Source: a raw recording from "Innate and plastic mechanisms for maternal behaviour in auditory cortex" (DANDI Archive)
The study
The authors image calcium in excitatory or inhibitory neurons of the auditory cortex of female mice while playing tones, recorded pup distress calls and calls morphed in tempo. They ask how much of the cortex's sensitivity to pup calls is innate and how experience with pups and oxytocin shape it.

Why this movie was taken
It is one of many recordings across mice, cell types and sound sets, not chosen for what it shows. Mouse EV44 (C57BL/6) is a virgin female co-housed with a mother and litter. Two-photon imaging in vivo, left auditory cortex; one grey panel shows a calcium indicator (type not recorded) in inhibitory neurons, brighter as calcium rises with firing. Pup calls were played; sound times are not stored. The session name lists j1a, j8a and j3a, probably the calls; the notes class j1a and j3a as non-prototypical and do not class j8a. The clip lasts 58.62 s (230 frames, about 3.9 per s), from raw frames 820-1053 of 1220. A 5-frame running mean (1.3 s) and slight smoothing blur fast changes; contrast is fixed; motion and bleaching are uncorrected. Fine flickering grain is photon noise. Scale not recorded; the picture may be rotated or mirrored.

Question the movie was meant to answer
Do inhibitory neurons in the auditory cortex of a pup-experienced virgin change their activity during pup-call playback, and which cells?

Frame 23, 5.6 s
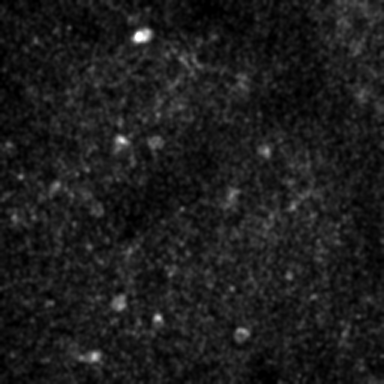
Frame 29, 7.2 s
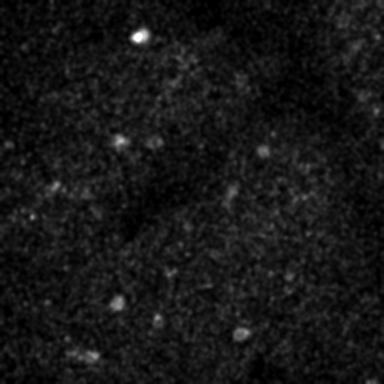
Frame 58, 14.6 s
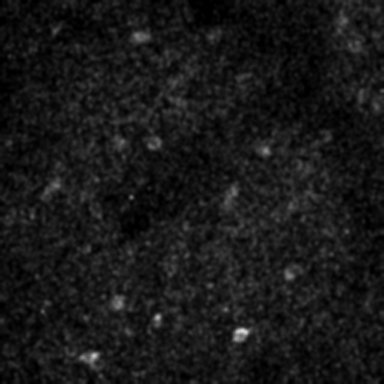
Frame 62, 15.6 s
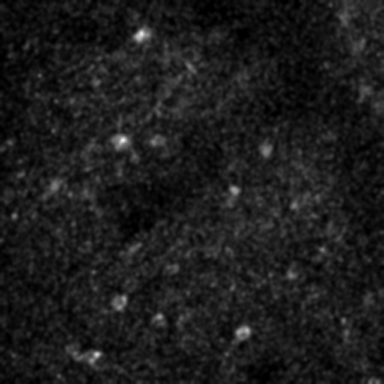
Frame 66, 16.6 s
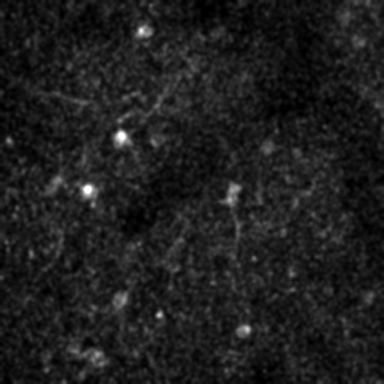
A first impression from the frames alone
The inhibitory network brightens as a whole about every ten seconds. Seen in frames: the haze rises in all parts of the field near 5.9, 16, 26 (weakly), 36, 47 and 57 s, lasting about two seconds each time, and several separated somata rise with it. Established knowledge: interneurons receive common thalamic and local excitation, and neuropil calcium sums many processes. Inference: such even spacing fits a fixed playback schedule better than spontaneous activity, but sound times are missing, and sound-triggered arousal or movement could give the same rhythm.

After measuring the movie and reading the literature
Inhibitory cells brighten on the imaging trial clock
About every 10.2 seconds the fine processes of inhibitory neurons, with a minority of their cell bodies, brighten together at one point of a 40-frame cycle, and two of five other recordings keep the same cycle, so these are most likely ordinary responses to a fixed sound schedule, although the sound times themselves are not stored.

Not testable here, and needed to prove the cause: sound times, a silent recording, the full 1220 frames, and behavioural movement. What follows separates what is seen from what is inferred.

SEEN. The haze of neurites rises by 17, 20, 7, 21, 17 and 9.5% at six points spaced by 40 frames, or 10.24 s. All six exceed the 90th percentile of off-phase rises, though the third, at 26 s, makes no clear peak. Nine of nine field blocks rise at the five clear events. The dark vessel also rises, by 8% (p 0.08), but the haze outstrips it (p 0.008). Among somata the claim must be narrowed: 9 of 18 rise at uncorrected p < 0.05 and 5 of 18 after correction. The whole haze brightens; the whole set of cells does not. Four of nine haze peaks in a check are off phase, so background activity is also present.

OTHER RECORDINGS. Period and phase were fixed from this movie and applied to the five others. Same-mouse recording 600 responds in 6 of 6 trials and EV31 in 3 of 5; the morphed-call recording is suggestive (3 of 6), while EV104 (2 of 5) and NV28 (0 of 6) show no locking. Counting all five, the match to the predicted phase has p = 0.0006. A spontaneous rhythm has no access to the acquisition clock; a playback schedule does.

COULD PROCESSING MAKE IT? The movie averages five frames, which cannot create a 40-frame cycle: averaged white noise never reached the observed folding, and slower noise did at p 0.0002. Averaging does widen the events. The clip is an excerpt, but raw-frame phase comes from its stated start and recurs in excerpts with other starts. It holds only six trials.

INFERRED. That pup calls drive the response. Sound-triggered arousal or movement is the main rival. Image speed rises most at this phase here, and second-most in EV31; rise and displacement correlate at 0.6 over six trials, not significantly. Yet two trials respond with shifts below 0.4 px, and recording 600 responds most with shifts of 0.1-0.7 px. Movements that do not shift the brain, and arousal of the kind described in PMC9905016, remain possible. Common excitation of interneurons was not tested.

KNOWN. The source abstract reports inhibitory responses to calls; its full text could not be opened. The nearest paper opened, PMC5876454, already shows bulk sound-evoked calcium in auditory cortical interneurons. The result is real in this movie and its likely explanation ordinary. Its practical gain is a probable trial clock, recovered in 3 of 6 recordings.

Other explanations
1. Sound-triggered arousal or movement (about 0.17 as main cause). For: speed rank 1 of 40 at phase 5 here and rank 2 in EV31; across the six trials here rise and displacement correlate at rho 0.6, not significant (p 0.21). Against: the 36.4 and 56.8 s trials rise 21% and 9.5% with shifts of 0.36 and 0.08 px; rec_15980600 has no speed rise (rank 27) yet responds most. Body movement that does not shift the brain is untested.
2. Motion or focus artefact (about 0.02). Rigid shift explains at most 1.7%; motion regression leaves folding p 0.0003; similarity to the mean image is no lower at phase 4-6 (0.893 against 0.886). Axial movement was not measured directly.
3. Spontaneous activity that happens to be spaced evenly (about 0.05). For: off-phase bumps. Against: held-out p 0.0006; smoothed autocorrelated noise gives this folding at p 0.0002.
4. Light leak, laser or detector fluctuation (about 0.01). For: the vessel rises 8% (p 0.08). Against: haze minus vessel still rises (p 0.008); absent in other recordings.
5. Response to a rig sound at trial start rather than to the call: not separable here, and included within schedule-locked.

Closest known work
Nearest opened: PMC5876454 (passages): sound-evoked GCaMP6f fluorescence of PV and SOM (and VIP) interneuron populations in mouse A1, summed over many cells. Same: bulk sound-evoked interneuron calcium. Differs: tones, transcranial imaging, zinc question. What is left as new is only the recovered 40-frame trial clock and a haze signal to pup calls, neither checkable against the source text.
PMC7677212, the source (not openable; abstract via): call-evoked inhibitory responses in the same dataset.
PMC9905016 (passages): sounds evoke stereotyped visual-cortex activity predicted by small body movements; basis of the arousal rival.
PMC8387235 (passages): pup-call responses in virgin left auditory cortex rise during co-housing; single units and photometry, not interneuron-specific.
PMC5253927 (passages): interneuron marker changes after maternal experience; no call-evoked interneuron calcium in the passages read.
PMC6795264 (Cohen & Mizrahi 2015): cited in PMC13321355; not openable.
PMC13321355 (passages): whole-brain c-Fos responses to pup calls; different method.

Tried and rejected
A first cell-by-cell test used coordinates that ignored the panel title strip and sampled wrong spots, including the vessel; discarded and redone. The chance of 0.004 that three recordings share a phase was computed after choosing the three that lock, so it is replaced by the held-out test over all five others. Image motion as main cause was tested by regression, displacement per trial and rigid-shift simulation and rejected. Averaging: white noise passed through the same 5-frame mean never reached the observed folding in 5000 runs. Assigning trials to calls was not attempted (six trials, unknown order).

